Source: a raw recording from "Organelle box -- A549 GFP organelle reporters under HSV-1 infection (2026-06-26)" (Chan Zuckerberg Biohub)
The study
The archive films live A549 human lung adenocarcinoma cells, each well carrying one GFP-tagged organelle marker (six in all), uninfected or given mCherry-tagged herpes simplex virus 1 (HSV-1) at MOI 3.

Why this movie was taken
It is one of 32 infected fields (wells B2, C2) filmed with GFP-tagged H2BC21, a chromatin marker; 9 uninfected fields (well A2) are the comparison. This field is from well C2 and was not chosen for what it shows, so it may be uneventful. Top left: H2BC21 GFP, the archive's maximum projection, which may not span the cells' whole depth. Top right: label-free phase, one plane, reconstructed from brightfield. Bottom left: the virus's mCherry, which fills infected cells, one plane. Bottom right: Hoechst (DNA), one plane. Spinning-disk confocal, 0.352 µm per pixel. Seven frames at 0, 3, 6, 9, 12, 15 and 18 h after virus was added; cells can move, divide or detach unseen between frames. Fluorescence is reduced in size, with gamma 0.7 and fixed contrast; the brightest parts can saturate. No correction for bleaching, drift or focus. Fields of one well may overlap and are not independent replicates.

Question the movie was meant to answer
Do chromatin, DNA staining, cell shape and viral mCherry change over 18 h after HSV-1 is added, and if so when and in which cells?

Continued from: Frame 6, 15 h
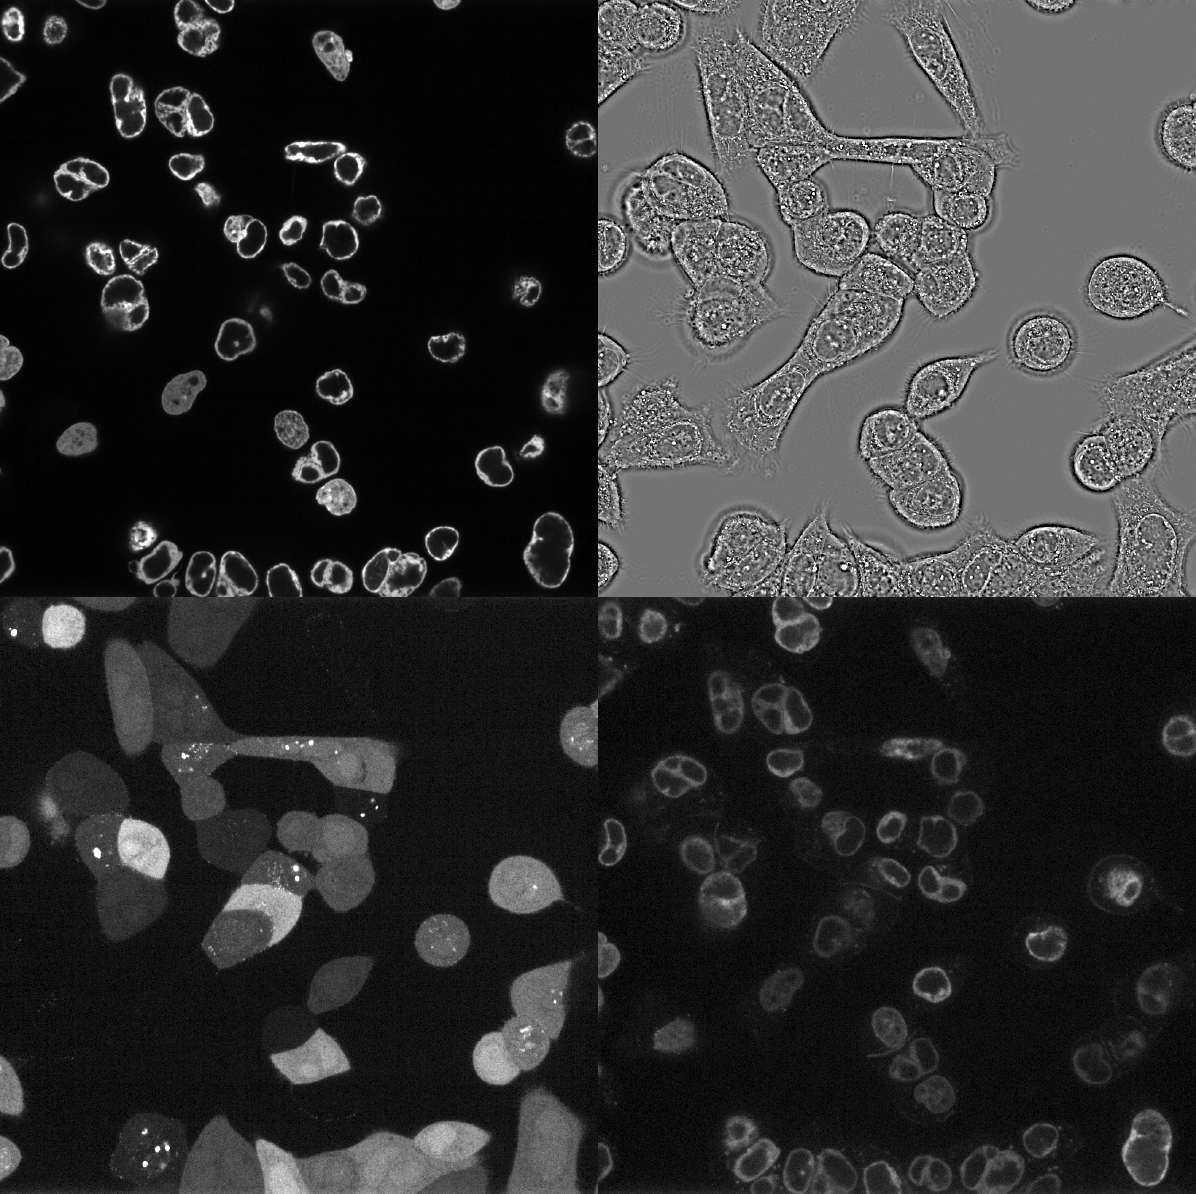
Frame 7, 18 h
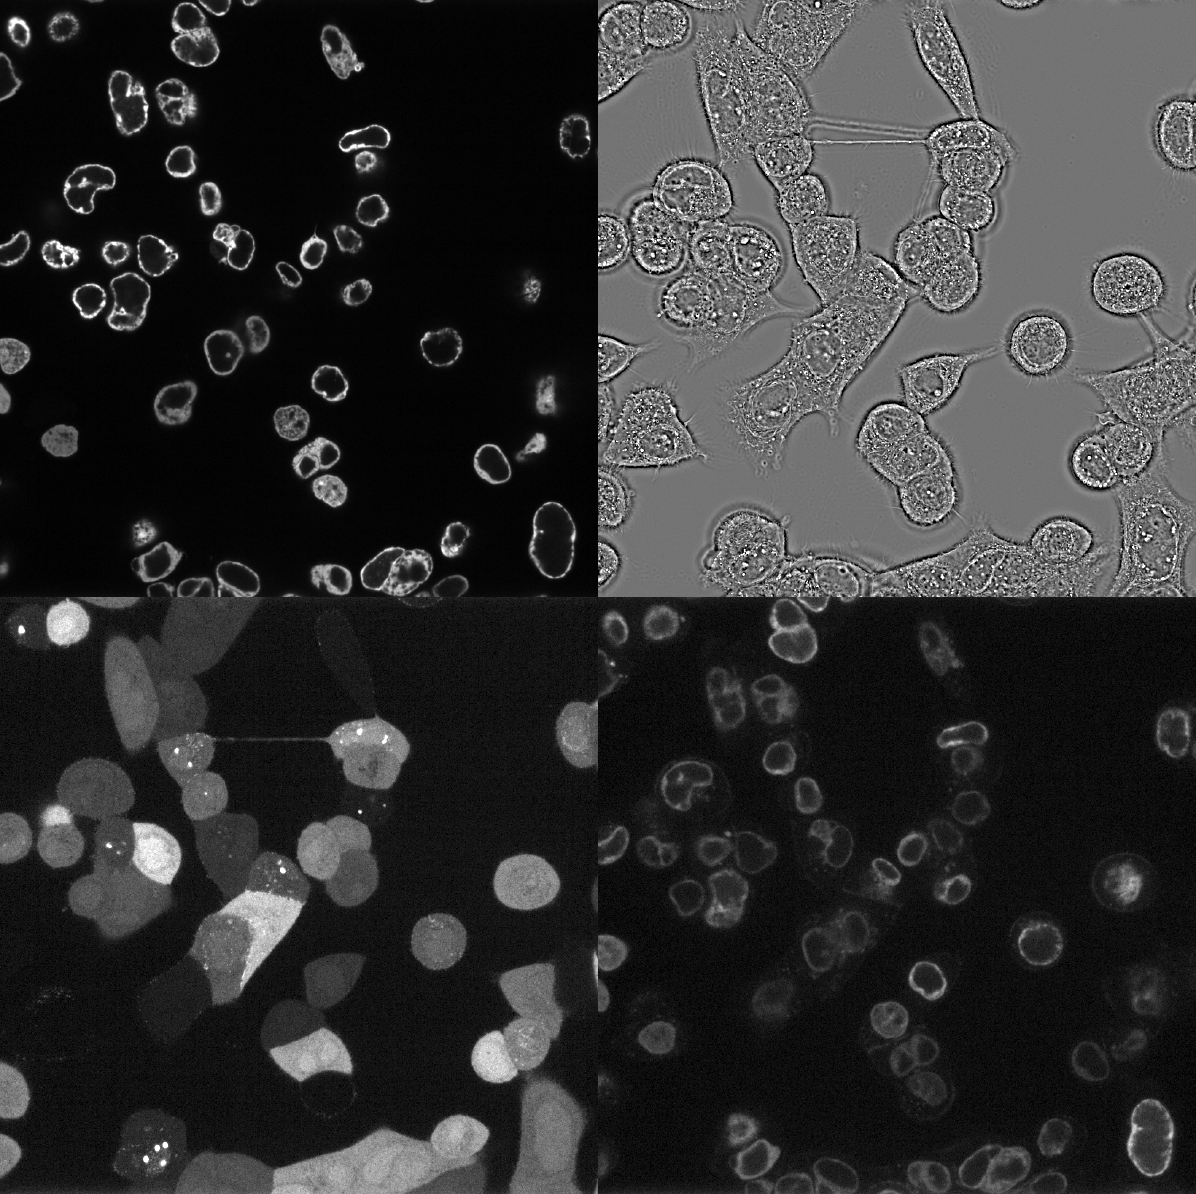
Infection has now reached some of the last holdouts. One of the two flat cells beside the late central-left group has opened a void, with a chromatin rim and a small remnant, and is dimly mCherry-positive. The spindle cell at the top also turns dimly positive as its chromatin becomes clumped and more deeply pocketed; both stay spread. The other flat cell, and the lowest cell of the rounded trio below the centre, keep unhollowed nuclei and no mCherry filling them. Delayed first infection or virus released by neighbours could explain the latecomers.

Even in nuclei that hollowed late, compartments seem to merge: the banded central-left nucleus and a multichambered one above it now each enclose one main void. In other work, small HSV-1 compartments coalesce into one large one as chromatin moves outward (PMC6832731). A separate round cell with its own ring-shaped nucleus is now visible beside the banded one. Several rims have become beaded, perhaps as marginal chromatin breaks up.

The cell spanning the upper gap has retracted, leaving a thin mCherry-containing tether, and its rod-shaped nucleus has shortened from about 26 to 22 µm, suggesting tension had been stretching it. Most infected cells still retain mCherry, so widespread lysis has not begun.

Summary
HSV-1 takes over A549 nuclei cell by cell. Viral compartments probably expand inside each nucleus and press host chromatin, marked by H2BC21, against the envelope, and viral gene expression fills the cell with mCherry. At 0 h nuclei were textured and no cell showed mCherry. By 3 h some cells had retracted, one cell had probably entered mitosis, and two cells with hollow nuclei were barely mCherry-positive. By 6 h about eight cells were dimly positive, most with hollow nuclei. Roughly half the nuclei were hollow by 9 h and about two thirds by 12 h, when the flat central-left group was reached; some holdouts followed by 18 h. Clearing could be well advanced before reporter was clear, but other dimly positive cells still had textured or granular nuclei. Some neighbouring cells came to share one mCherry-filled outline with two nuclei, perhaps by fusion. Later, some compartments seemed to merge, some rims thinned or became beaded, and a few nuclei shrank or clumped. Rounding pulled the layer apart, yet some infected cells stayed spread. Most kept their mCherry, so widespread lysis was not seen.

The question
Largely answered. Chromatin and mCherry clearly change: two cells by 3 h, scattered cells by 6 h, about half the field by 9 h, the central-left group from 12 to 15 h, and late holdouts at 18 h. At least two cells, one flat central-left cell and the lowest of the rounded trio, are still unhollowed and not filled by mCherry at 18 h. In three uninfected fields chromatin stayed textured, mCherry stayed at background, and cells spread, divided and closed gaps, whereas this field and two other infected ones lost covered area by 3 h. Early retraction therefore goes with the infected wells, though in any one cell it does not track mCherry reliably and an effect of the inoculum is not excluded. Hoechst redistributes with host chromatin, but its dimming is not DNA loss from infection, because it fades at least as far by 18 h in the uninfected fields. The order of clearing and reporter depends on the detection threshold, and three-hour steps limit the timing.

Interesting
1. Rounding can reverse. The spindle cell at the large gap was round from 3 to 9 h, yet elongated again by 12 h with a hollow nucleus and clear mCherry. Infected cells may regain adhesion. Moderately sure, given the tracking gaps; filming every 10 minutes with a focal-adhesion marker would test it.

2. Hoechst and H2BC21 part ways in the teardrop cell. At 15 and 18 h Hoechst forms a bright central mass while the histone signal is weak and clumped. Viral DNA poor in tagged histone, histone loss or collapsing chromatin could explain it. Low confidence, because a projection is compared with one plane; matched z-stacks with viral-DNA FISH or ICP8 staining would help.

3. The lowest cell of the rounded trio below the centre has mCherry puncta around its edge but a dark interior at 18 h, with a fainter outline at 15 h. The spindle cell at the top had similar edge dots at 15 h and a dim interior by 18 h, so the outline may mark virus or reporter-bearing debris collecting before a cell's own expression. The pattern is fairly clear, its origin a guess; co-culture with separately labelled donor cells, plus surface staining for viral glycoproteins, would test it.

